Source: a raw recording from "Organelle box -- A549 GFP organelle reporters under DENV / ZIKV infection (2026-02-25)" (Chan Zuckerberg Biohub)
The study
Live A549 human lung adenocarcinoma cells, each well carrying one GFP-tagged organelle marker (EDC4, MAP1LC3B, NCLN, ATP1B3 or GOLGA2), were imaged in 3D every 6 h on a spinning-disk confocal in two uninfected wells, one Dengue-infected well and one Zika-infected well. The collection allows organelle reporters to be compared across these conditions.

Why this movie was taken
It is one uninfected control field (well A2) of 36 fields filmed with this marker: 18 uninfected, 9 Dengue, 9 Zika. Left: GFP-MAP1LC3B, a marker for autophagosomes, as the archive's maximum projection, which may not span the cells' whole depth; gamma 0.7, fixed contrast, brightest parts can saturate. Right: label-free phase reconstructed from brightfield, one plane of the same field. 0.352 µm per pixel. Only 4 frames, at 0, 6, 12 and 18 h after the first; cells can move, divide or detach unseen between them. No virus was added to this well; in infected wells filming began a few hours after virus addition. No correction for bleaching, drift or focus was added. Fields of one well may overlap and are not independent replicates. The field was not chosen for what it shows and may be uneventful.

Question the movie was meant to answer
Without virus, how are the GFP-MAP1LC3B signal and the cells' number, shape and arrangement at each time point, and do they change over 18 h?

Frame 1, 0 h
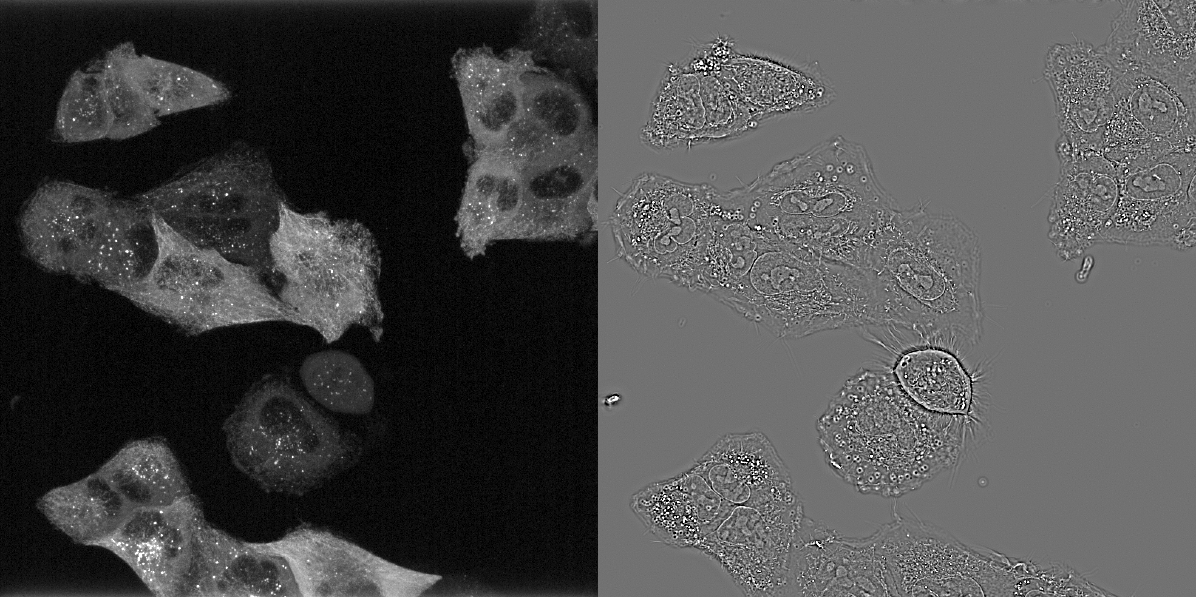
These A549 cells, an epithelial line from a lung tumour, are running baseline autophagy without virus, and this well shows how much the reporter and the cells vary on their own. LC3B normally circulates as a soluble pool; when autophagy machinery attaches it to phosphatidylethanolamine, it joins the membranes of forming autophagosomes, which then fuse with lysosomes, where acid dims GFP. Puncta therefore reflect formation minus clearance, and a single time point cannot give flux.

At 0 h most cells hold both pools: diffuse cytoplasmic GFP-MAP1LC3B around darker nuclei, plus scattered puncta, probably mostly autophagosomes, though aggregates can look similar. Puncta differ greatly between cells and crowd beside the nucleus in a few, while neighbours differ several-fold in diffuse signal, probably through unequal reporter expression. In the brightest cells the reporter also lies along fine fibres, probably microtubules, which LC3 is known to bind.

The cells form flat, spread islands with touching borders and ample bare substrate, so they have room to move and divide. One compact cell has pulled in, leaving retraction fibres, and its diffuse signal shows no clear nuclear gap. It may be entering mitosis, but no condensed chromosomes are resolved, so weak adhesion or stress remains possible.

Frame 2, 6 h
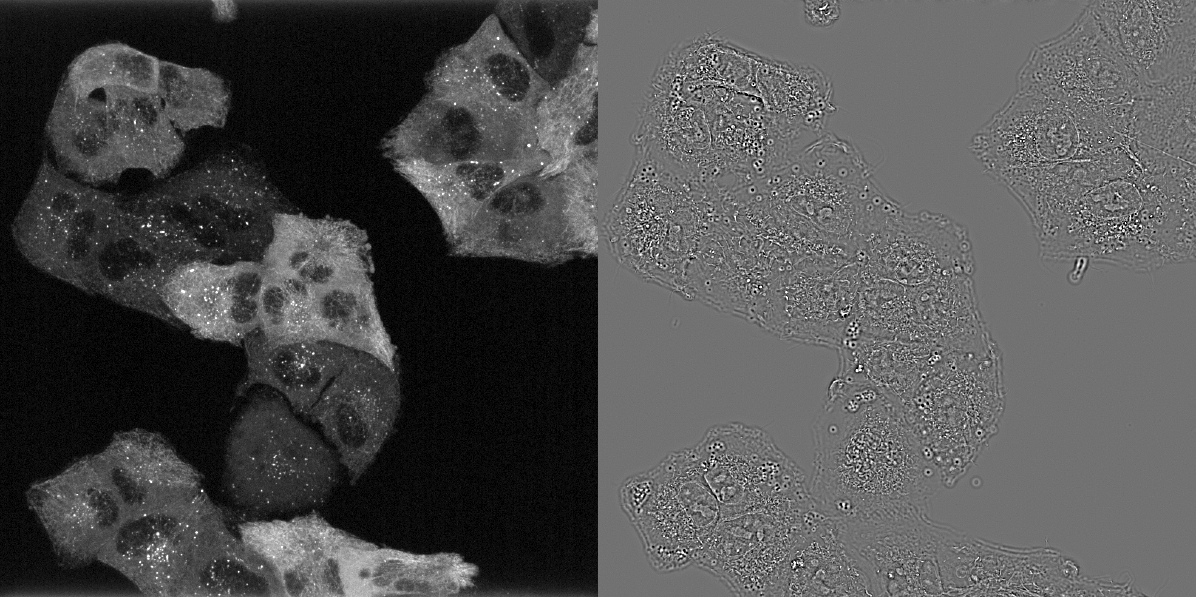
The uninfected cells are spreading, migrating and joining up, with no sign of a general change in autophagy. The upper island has widened until its thin margin meets the middle one, and dim cells now link the central and lower groups, so most of the separate islands have become one connected sheet. The right-hand island still stands apart, but its ruffled edge has pushed about 20 µm into bare substrate, more than a nuclear length, probably driven by actin protrusion while cell contacts hold.

The compact cell and its flat neighbour have given way to three spread, dim cells, two of them side by side along a narrow cleft. One division would explain the extra cell, but none was caught, the parent is uncertain, and a cell could have moved in. The pair may come from the compact cell. Alternatively, the third cell may be the compact one re-spread, since it shares its even signal without a clear nuclear gap; then the flat neighbour would have divided. A flat cell with this look need not be mitotic, since soluble GFP-LC3 can also fill the nucleus in other cell lines (PMC2843706). The bright central patch now shows about four nuclei where there were two, some small and lobed, perhaps newly formed after division.

GFP-MAP1LC3B puncta persist at much the same density, still uneven between cells. Their rearrangement fits continuing turnover, but flux cannot be read.

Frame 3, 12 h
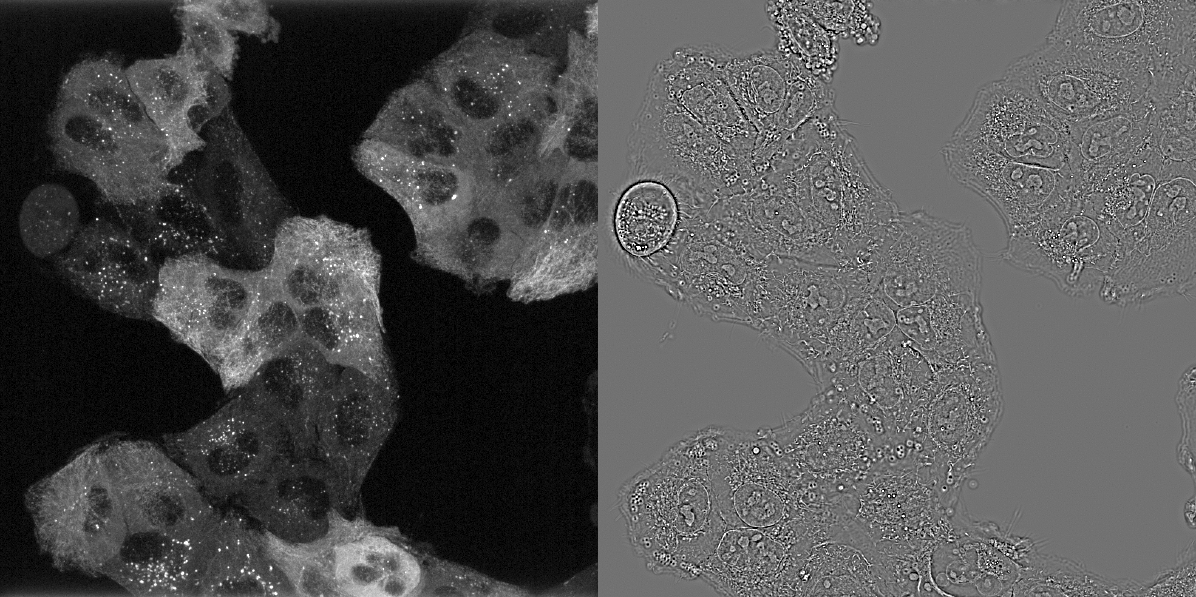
The uninfected cells keep migrating and knitting together, and probably dividing. The dim cells between the central and lower-left patches, already in contact with both, now number four instead of three and fill the junction more broadly. The right-hand island has advanced at its free edges, and cells entering from above have joined the upper island.

At the outer border of the upper-left group, where a spread cell with a lobed nucleus lay, one cell has rounded up. Its smooth, sharp phase outline and nearly even GFP-MAP1LC3B signal, with no oval nuclear gap, suggest mitosis, when cells round up and the nuclear envelope breaks down. A faint band of reduced reporter crosses it where phase shows a row of dense lumps, as a gathering chromosome plate would, although without a chromosome marker this is not certain. It still holds about 30 puncta, mostly small, roughly half as many as its spread neighbour. The right-hand island shows more nuclei, which fits division or arrival from outside the field.

In the bright central patch, small lobed nuclear gaps have given way to larger ovals, perhaps as nuclei re-expand after division. Puncta have become more conspicuous in one cell there but remain sparse in others, so autophagosome abundance probably varies cell by cell rather than rising throughout. Fibrous reporter remains strong in bright edge cells, consistent with microtubule association.

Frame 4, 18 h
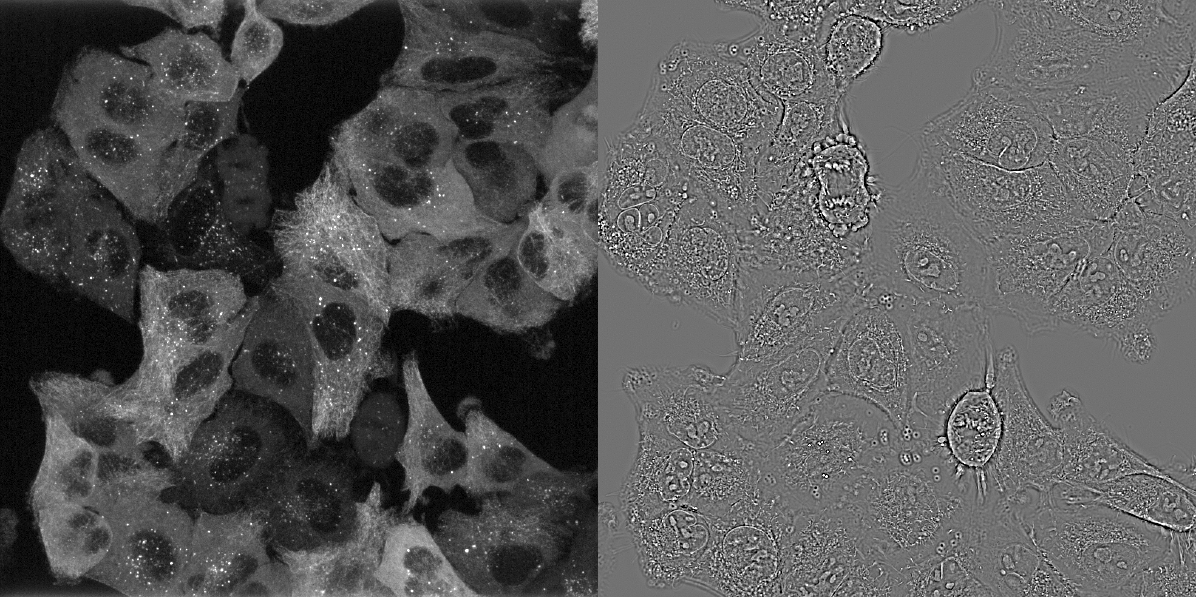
The uninfected population is clearly proliferating. Just below the upper island, where a dim spread cell with an intact nucleus stood at 12 h, one dim cell is in anaphase: two parallel bars excluding GFP-MAP1LC3B, about 13 µm apart, match paired bands in phase, as expected for separating chromosome sets, and its blebbing margin fits cortical contraction as it divides. A second rounded cell, held by retraction fibres below the central patch, has even signal and a faint midline band matching a row of dense lumps in phase, so it is probably near metaphase. Each holds fewer than 20 puncta, against 60 or more in dim spread cells nearby. Autophagosome synthesis is repressed in mitosis in other cells, but LC3 puncta can outlast their formation by about 30 min and report it poorly (PMC7138195); rounding could also contribute.

The cell rounded at 12 h is no longer there. A spread cell with several small nuclear compartments occupies its place, beside one neighbour as before, so no second daughter is evident. If it is the same cell, it survived and may have left mitosis without separating cleanly; however, a lobed nucleus was visible at this border at 0 and 6 h, and the rounded cell's identity and fate remain uncertain.

Migration has brought the central and right-hand islands into contact, with a dim cell now wedged between bright ones whose fibrous reporter is prominent. Puncta remain uneven, without a field-wide rise: over 18 h, growth and rearrangement change far more than visible autophagy, although flux remains unmeasured.

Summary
These uninfected A549 cells turn over cytoplasm by basal autophagy while they migrate and divide. GFP-MAP1LC3B exchanges between a soluble pool and a lipid-bound pool on autophagosomes, and lysosomes later degrade or quench part of it, so puncta show a balance rather than flux.

At 0 h separate flat islands hold diffuse reporter and uneven puncta, and one cell is compact with retraction fibres. By 6 h ruffled edges have advanced, spread cells occupy the compact cell's place, perhaps after a division, and all but the right-hand island have joined into one sheet. By 12 h these contacts have broadened, and a rounded cell at the upper-left border is probably in mitosis. By 18 h a spread cell with several small nuclear compartments lies where that cell was, one cell shows paired chromosome-like bands that fit anaphase, and another is rounded, probably near metaphase. The right-hand island has now joined too. Growth and migration, rather than a visible autophagy response, dominate these 18 h.

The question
The movie answers this partly. Cell number rises about twofold: visible nuclei, counted by eye and so approximate, go from about 23 (0 h) to 30 (6 h), 37 (12 h) and 45 (18 h), through division and also arrival from outside the field. Cells cover roughly 40-45% of the field at 0 h and about 80% at 18 h. Arrangement changes from separate islands (0 h) to one joined left-hand sheet beside a separate right-hand island (6 and 12 h) to a nearly continuous sheet (18 h); most cells stay flat, with occasional compact or rounded ones in the 0, 12 and 18 h frames. GFP-MAP1LC3B remains diffuse with scattered puncta in all four frames, very unequal between cells. Typical diffuse signal stays within about 10%, and puncta per cell area hold steady to 12 h. At 18 h they are about 10-25% lower, most clearly for the brightest puncta, a small change that slightly softer focus or a changed mix of cells could cause. Flux cannot be read, and 6 h gaps hide lineages. Two other uninfected fields also fill in without a field-wide rise in puncta, but this movie cannot show any viral effect.

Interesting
1. The two dividing cells at 18 h hold fewer than 20 puncta each, against 60 or more in dim spread cells; the rounded cell at 12 h holds about 30, so the reduction is not equal. Autophagosome formation is repressed in mitosis in other cells, but LC3 puncta are a poor readout there because they can persist for about 30 min (PMC7138195). Imaging every minute or so with a chromosome marker and a short-lived early marker such as ATG13 or WIPI2 would test it.

2. Bright cells carry fibrous reporter in all four frames, and similar fibres appear in other uninfected fields. Microtubule binding, perhaps favoured by high expression, is likely but unproven. A tubulin dye, nocodazole and the lipidation-deficient G120A mutant would separate microtubule binding from membrane-bound LC3B, and endogenous LC3B staining would show whether overexpression matters.

3. Large puncta cluster near nuclei in the lower-left island in all four frames, with fewer of the brightest at 18 h, although the same cells cannot be followed with certainty. They could be autophagosomes gathered for lysosomal fusion, slow clearance, or long-lived aggregates; I cannot choose between these. LAMP1 and p62 staining, a tandem mCherry-GFP reporter and G120A would help.

4. The upper-left border holds a lobed nucleus at 0 and 6 h, a rounded cell at 12 h and a cell with several nuclear compartments at 18 h, with no extra daughter evident. Mitotic exit without clean separation is possible, as is a lobed nucleus that simply persisted; confidence is low. A chromosome marker imaged every few minutes would decide.

